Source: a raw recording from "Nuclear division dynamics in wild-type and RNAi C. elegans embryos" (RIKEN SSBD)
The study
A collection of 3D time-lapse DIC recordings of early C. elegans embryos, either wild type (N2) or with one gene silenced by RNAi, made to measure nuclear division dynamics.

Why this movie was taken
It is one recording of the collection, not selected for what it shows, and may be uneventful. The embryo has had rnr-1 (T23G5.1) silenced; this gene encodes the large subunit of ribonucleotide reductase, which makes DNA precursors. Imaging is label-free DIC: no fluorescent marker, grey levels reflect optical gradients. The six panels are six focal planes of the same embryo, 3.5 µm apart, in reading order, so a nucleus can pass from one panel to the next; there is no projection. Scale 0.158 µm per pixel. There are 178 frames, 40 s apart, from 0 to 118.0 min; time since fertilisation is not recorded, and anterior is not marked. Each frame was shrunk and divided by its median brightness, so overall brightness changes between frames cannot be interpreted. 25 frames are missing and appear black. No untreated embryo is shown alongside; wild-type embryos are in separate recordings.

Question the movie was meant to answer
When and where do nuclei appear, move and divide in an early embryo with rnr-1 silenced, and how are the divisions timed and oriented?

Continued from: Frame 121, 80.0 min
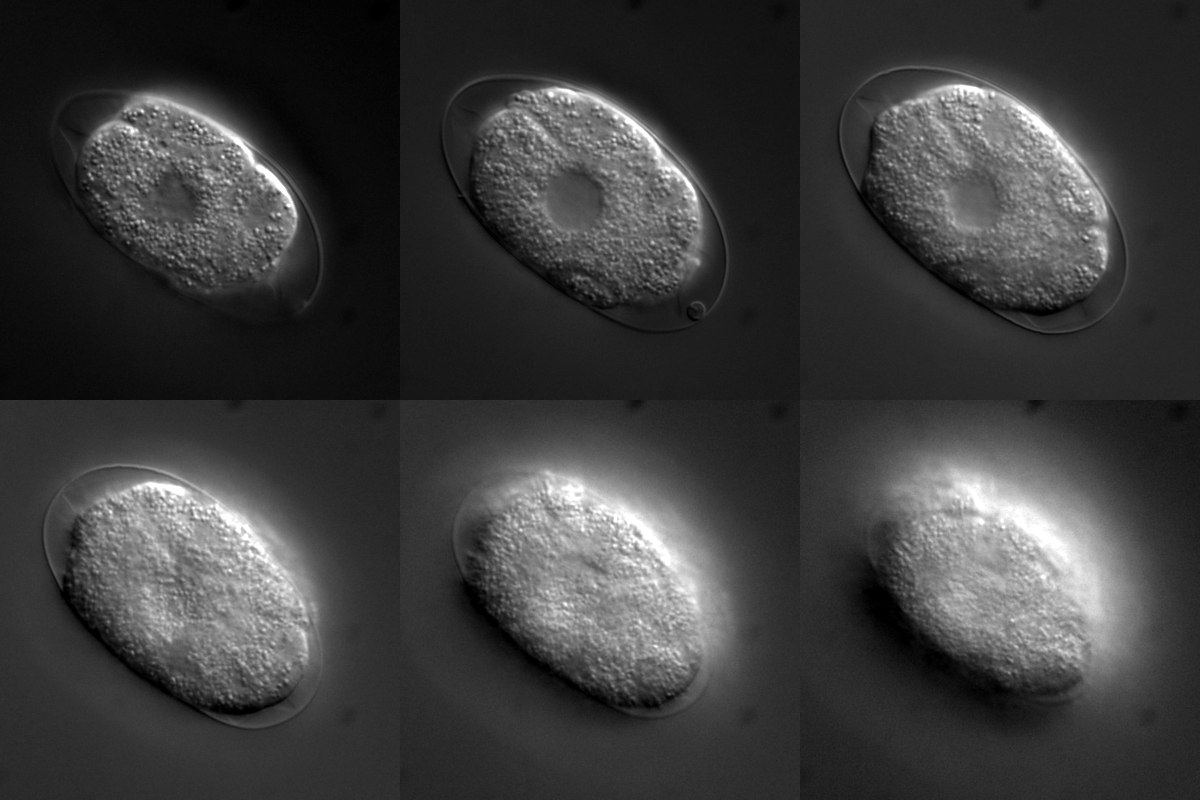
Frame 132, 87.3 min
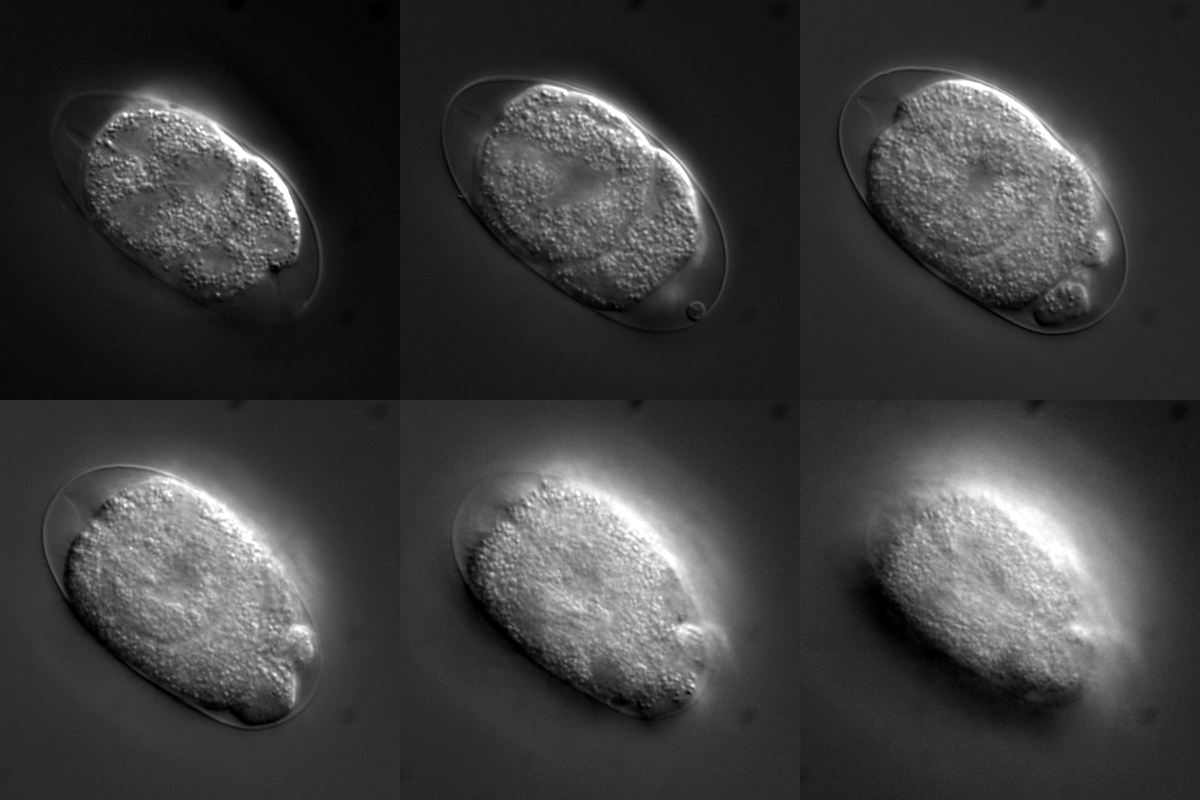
The EMS cell has finally entered mitosis, about 35 min after its nucleus first became visible. The nucleus moves back 3–4 µm toward the posterior and one flank after 80 min and fades from the third plane. It is still round at 84.7 min, angular at 85.3, as if pulled on by spindle microtubules, and its outline is gone by 86.7, bracketing envelope breakdown. What remains is an irregular granule-poor centre with several separate patches. These may be spindle and asters. More than two poles are possible if centrosomes kept duplicating or failed P2 contributed its own, but no spindle is resolved. The delay fits checkpoint restraint.

An oblique boundary beside the nucleus, visible from about 82.7 min and crossing the embryo at 84.7–85.3, separates EMS from the ABa side. By 87.3 it becomes a broad arc through the second to fourth planes, as expected from mitotic rounding, so EMS remains bounded by membrane there. The P2-side lobe sharpens around 82.7–84.7, then relaxes again.

At 84.0, two granule-poor patches lie near the anterior end, either asters or small re-forming nuclei. ABa's cortex, still smooth at 85.3 min, bulges into lobes by 86.7–87.3, about 14 min after its last contraction began, supporting a cortical cycle running independently of EMS.

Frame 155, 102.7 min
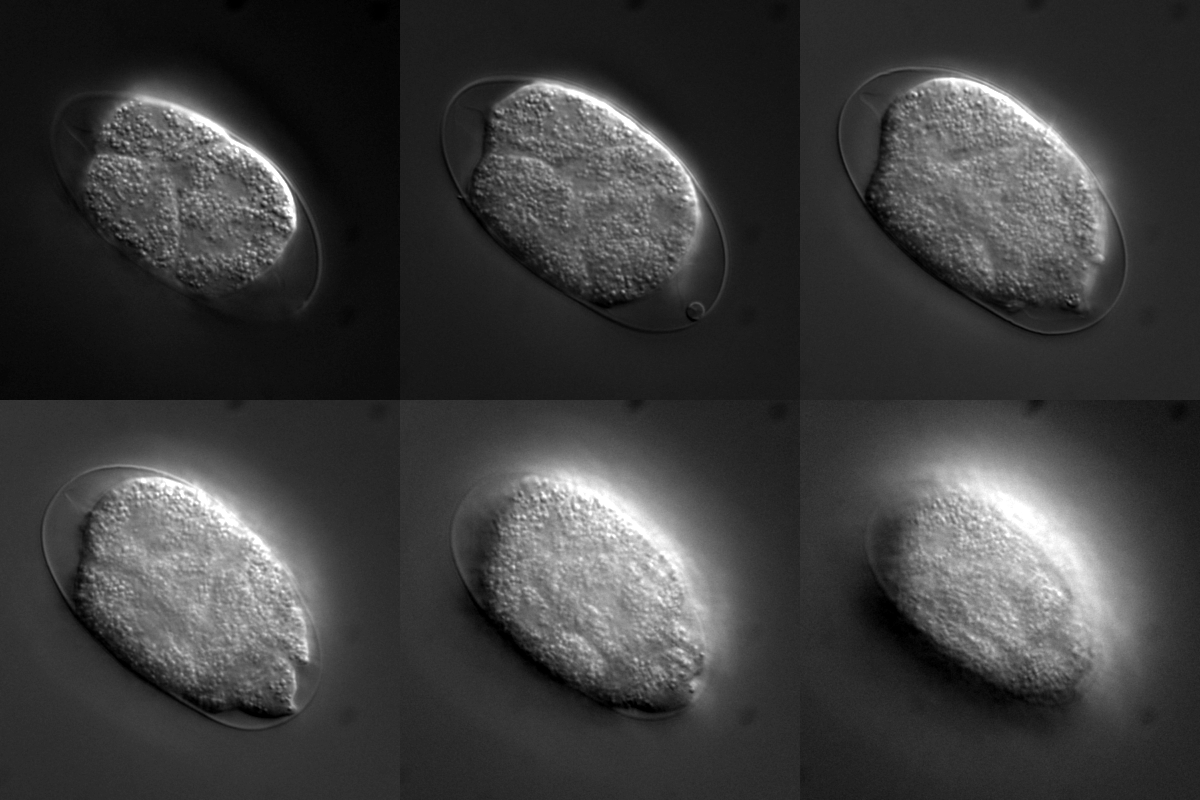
EMS has probably passed from mitosis into furrowing, forming surface boundaries without clear daughter nuclei. Its granule-poor areas spread and separate at 90–92.7 min, fitting spindle poles and asters. At 93.3–94.0, roughly 7–8 min after envelope breakdown, a cleft splits the posterior end and runs inward obliquely, about 30° from the embryo's long axis. Wild-type EMS divides across that axis, so the spindle may be misoriented or multipolar. The cleft could instead be the old EMS–P2 furrow reactivating.

Already at 94.0–94.7 min a second line meets this cleft in the uppermost plane, outlining a rounded cell-like compartment. It reaches the upper three planes by 97.3 and persists at 102.7 in the upper two as the posterior lobes flatten together. Only uncertain lines appear deeper, so complete cytokinesis is unproven. Lacking distinct nuclei, the compartments may hold scattered, unequally shared or unresolved DNA.

ABa's anterior lobes sharpen by 92.7 min, then flatten by about 95–97 without a lasting daughter. A new mid-plane notch at 101.3–102.7 suggests another contraction, extending the apparent cortical cycle.

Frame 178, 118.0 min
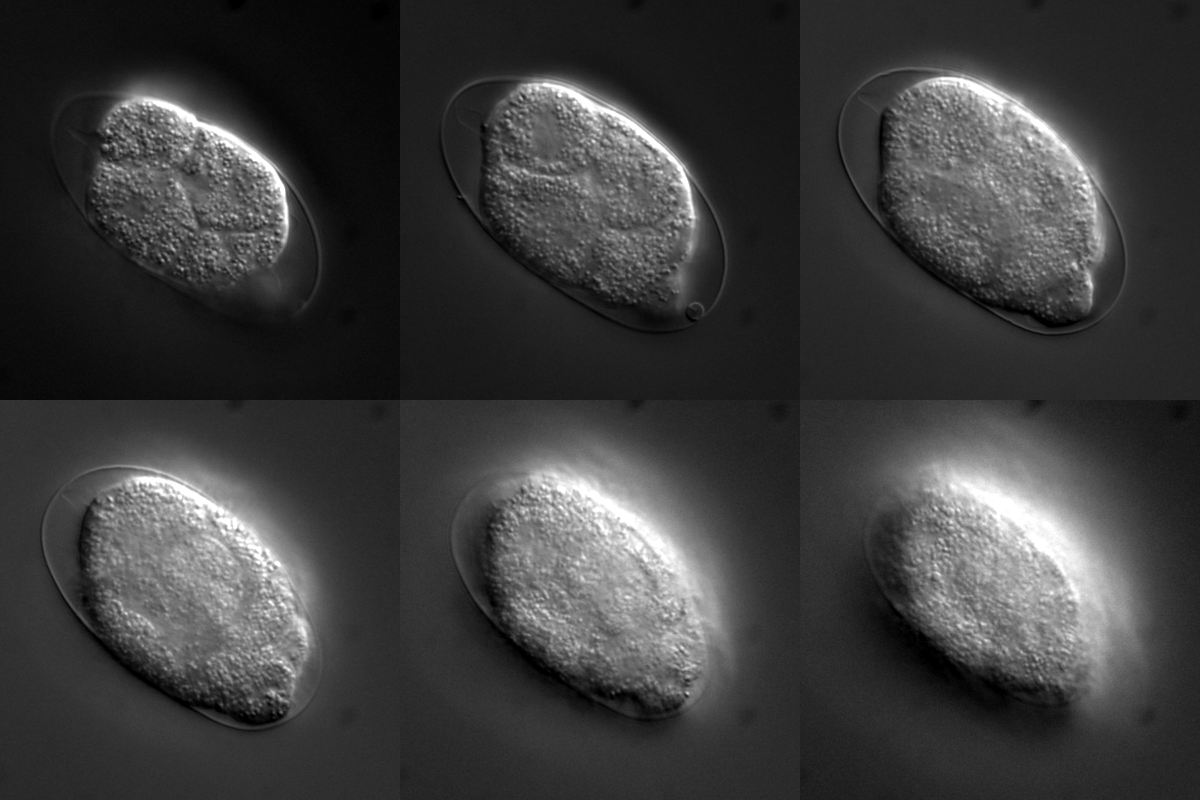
The embryo is still cycling its cortex and redrawing cell boundaries, without a clearly productive nuclear division. ABa's anterior cortex breaks into ragged lobes at 104.0–108.0 min, smooths by about 109.3–110.7, then forms a flank notch and a line that mark off a small anterior lobe from 114.0 min. Successive contractions of this end have begun roughly 11–15 min apart, still without a distinct nucleus, which supports my guess of a cytoplasmic cycle escaping replication control.

The posterior cleft persists, so that membrane is more stable than earlier furrows. In the uppermost plane, a neighbouring compartment rounds up around 110.7–115.3 min, then flattens into angular junctions as a new flank notch appears at 116.7–118.0, perhaps another mitotic contraction and relaxation.

These boundaries fade with depth, where a broad granule-poor core spreads through the middle planes. It probably contains microtubule asters or scattered chromatin, possibly in shared cytoplasm, though oblique membranes could be hidden. Wild type would normally have over twenty cells by now; RNR-1 depletion has left only a few uncertain compartments, uncoupling cortical cycling from orderly nuclear division.

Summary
The zygote carried out its replication-independent mechanics well. Its polarised cortex formed and relaxed a pseudocleavage furrow (0–16 min), and the pronuclei met at 7.3–8 min, centred by 19.3 and rotated to the long axis by 22. Envelope breakdown came between 22 and 24 min, about 15–16 min after meeting against about 5 in a wild-type recording. Unequal cleavage began around 28–29. AB furrowed from about 43 min, on a wild-type interval, and P1 from about 48.

No recognisable nucleus re-formed in AB or P1, though wild-type recordings show them within about 3–5 min of furrowing. The later cycles became disorderly. Furrows formed but boundaries faded, sometimes returning, so several divisions look incomplete. ABp and EMS then built large nuclei beside the first cleavage plane and kept them until about 69 and 85–87 min. Their sisters ABa and P2 showed none, yet ABa's cortex contracted every 11–15 min, without a lasting daughter until possibly the small lobe at 114–118 min. By 118 min only a few compartments remained, with no distinct nuclei.

Scarce dNTPs probably leave DNA unreplicated, engaging the checkpoint in nucleated cells and obstructing chromosome separation. In other work rnr-1 RNAi delays envelope breakdown and gives a cut first division (PMC4521082). Centrosome and cortical cycles seem to continue. DIC shows neither DNA nor checkpoint activity, so this mechanism is inferred.

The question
The movie answers this partly. Pronuclear movements are clear at 0–22 min, and first-mitosis timing is bracketed by 22.0–29.3. The zygote's spindle lay lengthwise (25.3–32.7), AB's probably crosswise, turning oblique (43.3–44.7), and P1's cleavage was lengthwise and unequal (48–50). P1 furrowed about 5 min after AB, against 2–3 min in wild-type recordings.

ABp and EMS nuclei were visible from about 50–51.3 min and broke down at 68–69.3 and 85.3–86.7. EMS cleavage is uncertain, with an oblique cleft from 93.3–94 min. Nuclear division after the first mitosis is largely unresolved, because paired daughter nuclei were never clear, frames are missing, and the wild-type recordings' temperature match is unknown.

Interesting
1. Only ABp and EMS, the daughters touching across the first cleavage plane, regained nuclei, while ABa's cortex contracted from near 61, 72, 87, 102 and 114 min. DNA caught near that plane could have left ABa and P2 with little, letting them escape checkpoint restraint, as enucleated embryos keep cycling their centrosomes (PMC10627822). The pattern is fairly certain; its cause is a guess. Histone and centrosome markers, with and without CHK-1 depletion, would test it.

2. P2's lobe formed by 50 min, lost its boundary by 56.7, then repeatedly rounded and flattened. Trapped DNA could prevent abscission, or an oblique membrane could be hidden. Regression is moderately likely. Membrane and histone markers, or a dye injected into one cell, would distinguish these.

3. The EMS nucleus travelled about 5 µm forward at 75.3–79.3 min, beside a persisting ABp boundary, then 3–4 µm back before breakdown. Microtubules may have re-centred it as EMS changed shape, or cell movement may have carried it. The movement is fairly certain, its mechanism weakly supported. Tubulin and membrane imaging, plus acute dynein inhibition, could test it.

